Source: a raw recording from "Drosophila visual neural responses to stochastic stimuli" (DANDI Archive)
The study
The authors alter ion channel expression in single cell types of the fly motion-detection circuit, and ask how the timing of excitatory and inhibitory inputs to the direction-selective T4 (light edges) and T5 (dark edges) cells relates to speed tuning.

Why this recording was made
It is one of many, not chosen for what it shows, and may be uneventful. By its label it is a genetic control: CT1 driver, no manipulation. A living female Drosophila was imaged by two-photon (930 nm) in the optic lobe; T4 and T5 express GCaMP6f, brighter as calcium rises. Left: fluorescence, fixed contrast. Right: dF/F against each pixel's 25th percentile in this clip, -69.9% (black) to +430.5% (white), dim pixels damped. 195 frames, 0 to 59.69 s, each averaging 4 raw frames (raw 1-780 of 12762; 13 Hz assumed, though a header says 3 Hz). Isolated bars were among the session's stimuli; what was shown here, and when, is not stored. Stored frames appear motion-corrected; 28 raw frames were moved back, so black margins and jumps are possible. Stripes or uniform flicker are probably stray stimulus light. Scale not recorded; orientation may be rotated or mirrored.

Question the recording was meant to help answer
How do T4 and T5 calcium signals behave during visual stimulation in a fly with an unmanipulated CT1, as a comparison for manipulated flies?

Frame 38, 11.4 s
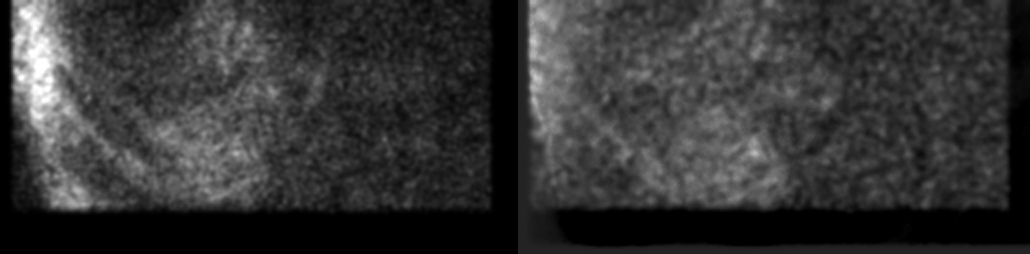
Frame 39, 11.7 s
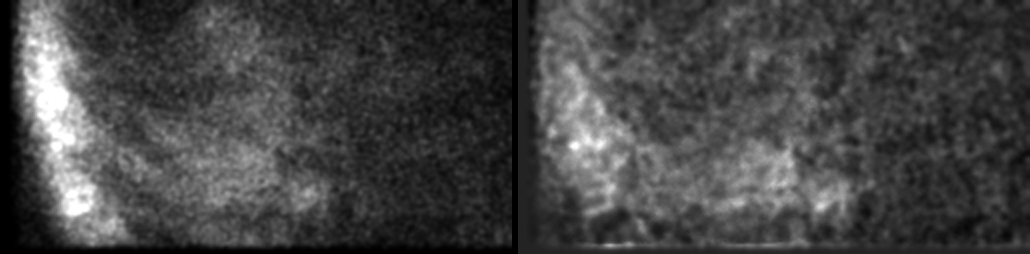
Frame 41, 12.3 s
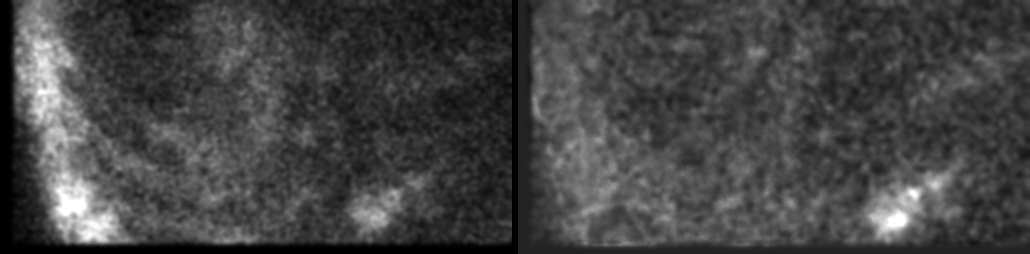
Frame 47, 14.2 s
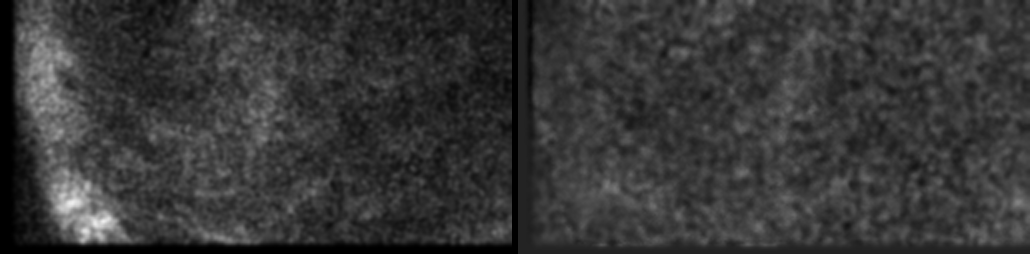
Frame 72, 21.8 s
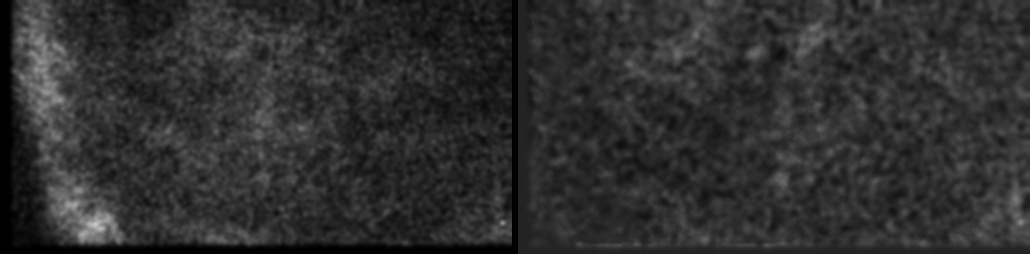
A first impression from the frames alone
The strip used follows sweep direction, not light polarity. Frames: sweeps away from the band at 11.4-13.2 and 24.0-25.2 s use the lower strip, although even stray light is rising around the first and falling around the second. Sweeps toward the band at 32.6-34.5 and 44.9-46.5 s use the upper strip, again once near a rise and once near a fall. Each strip answers the other direction only weakly, for example a faint oblique strand in the upper strip at 12.3 s. Known: T4 (light edges) and T5 (dark edges) of the same direction subtype share a lobula plate layer, while their dendrites lie in different neuropils. Inference: sorting by direction across both polarities favours lobula plate terminals over dendrites as the source, and may show T4 and T5 converging in one plane.

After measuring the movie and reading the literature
Sweep direction picks the strip in this fly
In this fly, two neighbouring strips each glowed mainly for one sweep direction, once as the scene brightened and once as it darkened, which fits the known layering of T4 and T5 nerve endings by direction.

The tests the finding most needs cannot be run here: stimulus logs, a layer marker, separate T4 and T5 labels, and repeats of each condition. What can be tested is whether the strip that lights up depends on travel direction or on the sign of the light change.

In this fly it depends on direction, in 4 of 4 sweeps. Spots run away from the bright band along the lower strip in frames 39-44 and 79-84, and toward it along the upper strip in 107-113 and 147-152. The favoured strip rises by 57, 43, 60 and 40 grey levels and the other by 2, 15, 14 and 20; quiet windows give 3-4. The second strip is therefore not silent. Scene light steps up, down, up, down across the four sweeps by two measures. Without drawn strips, direction preference in brightening sweeps predicts that in darkening sweeps (r=0.57-0.65 at the middle threshold, no spatial shift as high), while polarity preference hardly carries over (-0.07 to 0.13).

The wider record is mixed. Two of five other movies show direction clearly dominant (2924, r=0.54 against 0.30 for polarity; 2614, 0.62 against 0.02). In 3049 both sort pixels, polarity more (0.60 against 0.51). In the CT1 cac-RNAi fly 3074 polarity dominates (0.50 against 0.18), and direction vanishes with a different crop. 3400 passes only with a crop chosen for another movie. Their fields may include more dendrites, but that was not tested. The claim is thus about this fly.

Processing is unlikely to have made it. Averaging four frames blurs timing and can smear a moving spot, and fixed contrast with gamma 0.9 distorts amplitudes, so the indices are approximate; under 0.04% of pixels are saturated. Motion correction left margins just before sweeps 1 and 2, not in the frames measured. Projection is not involved, but out-of-focus light could feed the weak strip. The excerpt is the limit that matters: 780 of 12762 raw frames give one trial per combination. The change panel was not used.

The mechanism is inferred: neighbouring lobula plate layers, each with T4 and T5 terminals of one direction subtype. The stronger left-band rise in brightening sweeps (121 and 111 against 67 and 49) fits T4 dendrites in the medulla. The review PMC7069908 already describes this layering for both cell types, PMC13211874 uses edges of both polarities to assign terminals to layers, and PMC5047565 maps mixed terminals. The source paper could not be opened. Nothing is left as new; the looser sorting of dark sweeps depends on background treatment.

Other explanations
1) Strips are T4 or T5 dendrites. For: the field includes other neuropil, and polarity sorts pixels in 3049 and 3074. Against: one strip answers both polarities here; polarity r is -0.07 to +0.15 in this fly. About 6%.
2) Polarity misjudged from stray light. For: no stimulus log; light began rising at frames 28-33, before sweep 1, so the sweep may not be the first light change. Against: two light measures step up, down, up, down, and band size alternates with them. About 4%.
3) Focus shift or motion. For: shifted frames (34-38, 76-77) precede sweeps 1 and 2. Against: spots travel over 4-6 unshifted frames, in opposite directions in separate strips. About 2%.
4) Weak response of the other strip: null-direction response, axons of passage or out-of-focus light; not resolved.

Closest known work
Nearest opened: PMC7069908, a review citing Maisak et al. 2013: each lobula plate layer encodes a different direction, T4-only and T5-only drivers give the same result, T4 prefer light and T5 dark edges. Same rule; differs in using separate drivers and gratings for the layer map.
PMC13211874 (opened): ON and OFF edges in four directions, terminals assigned to layers A-D. Same protocol type; different question.
PMC5047565 (opened): T4 and T5 terminals imaged together, sublayers by direction, gratings only.
PMC5582866 (not opened; abstract): four direction subtypes of both cells.
Left as new: nothing beyond another example.

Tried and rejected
Corrected from the first version: sweep 2's baseline lay after the event, so it was redone with a pre-event one, and this movie had used x>280 while the others used x>150, so both were run on all six.
Results against the reading: 3400 direction r=0.16-0.20, P 0.13-0.215 at x>150 (0.32-0.43, P<0.005 at x>280, a crop chosen for another movie) and no consistent travel. 3074: direction 0.16-0.20 at x>150, -0.07 to -0.01 at x>280; polarity 0.46-0.67. 3049: polarity 0.58-0.72, above direction 0.25-0.60. 2924: polarity 0.26-0.37, also above its shift null, though its quiet window gave 0.24. Plain map correlations favoured direction only partly: 3049 and 3074 had brightening sweeps alike across directions (0.49, 0.49) and darkening sweeps alike (0.53, 0.68); in this movie D2/D4 was 0.57 against L3/D4 0.59. Travel in 2924's first pair was weak (rho 0.28, 0.21).
The left edge as light monitor was dropped: late drift.

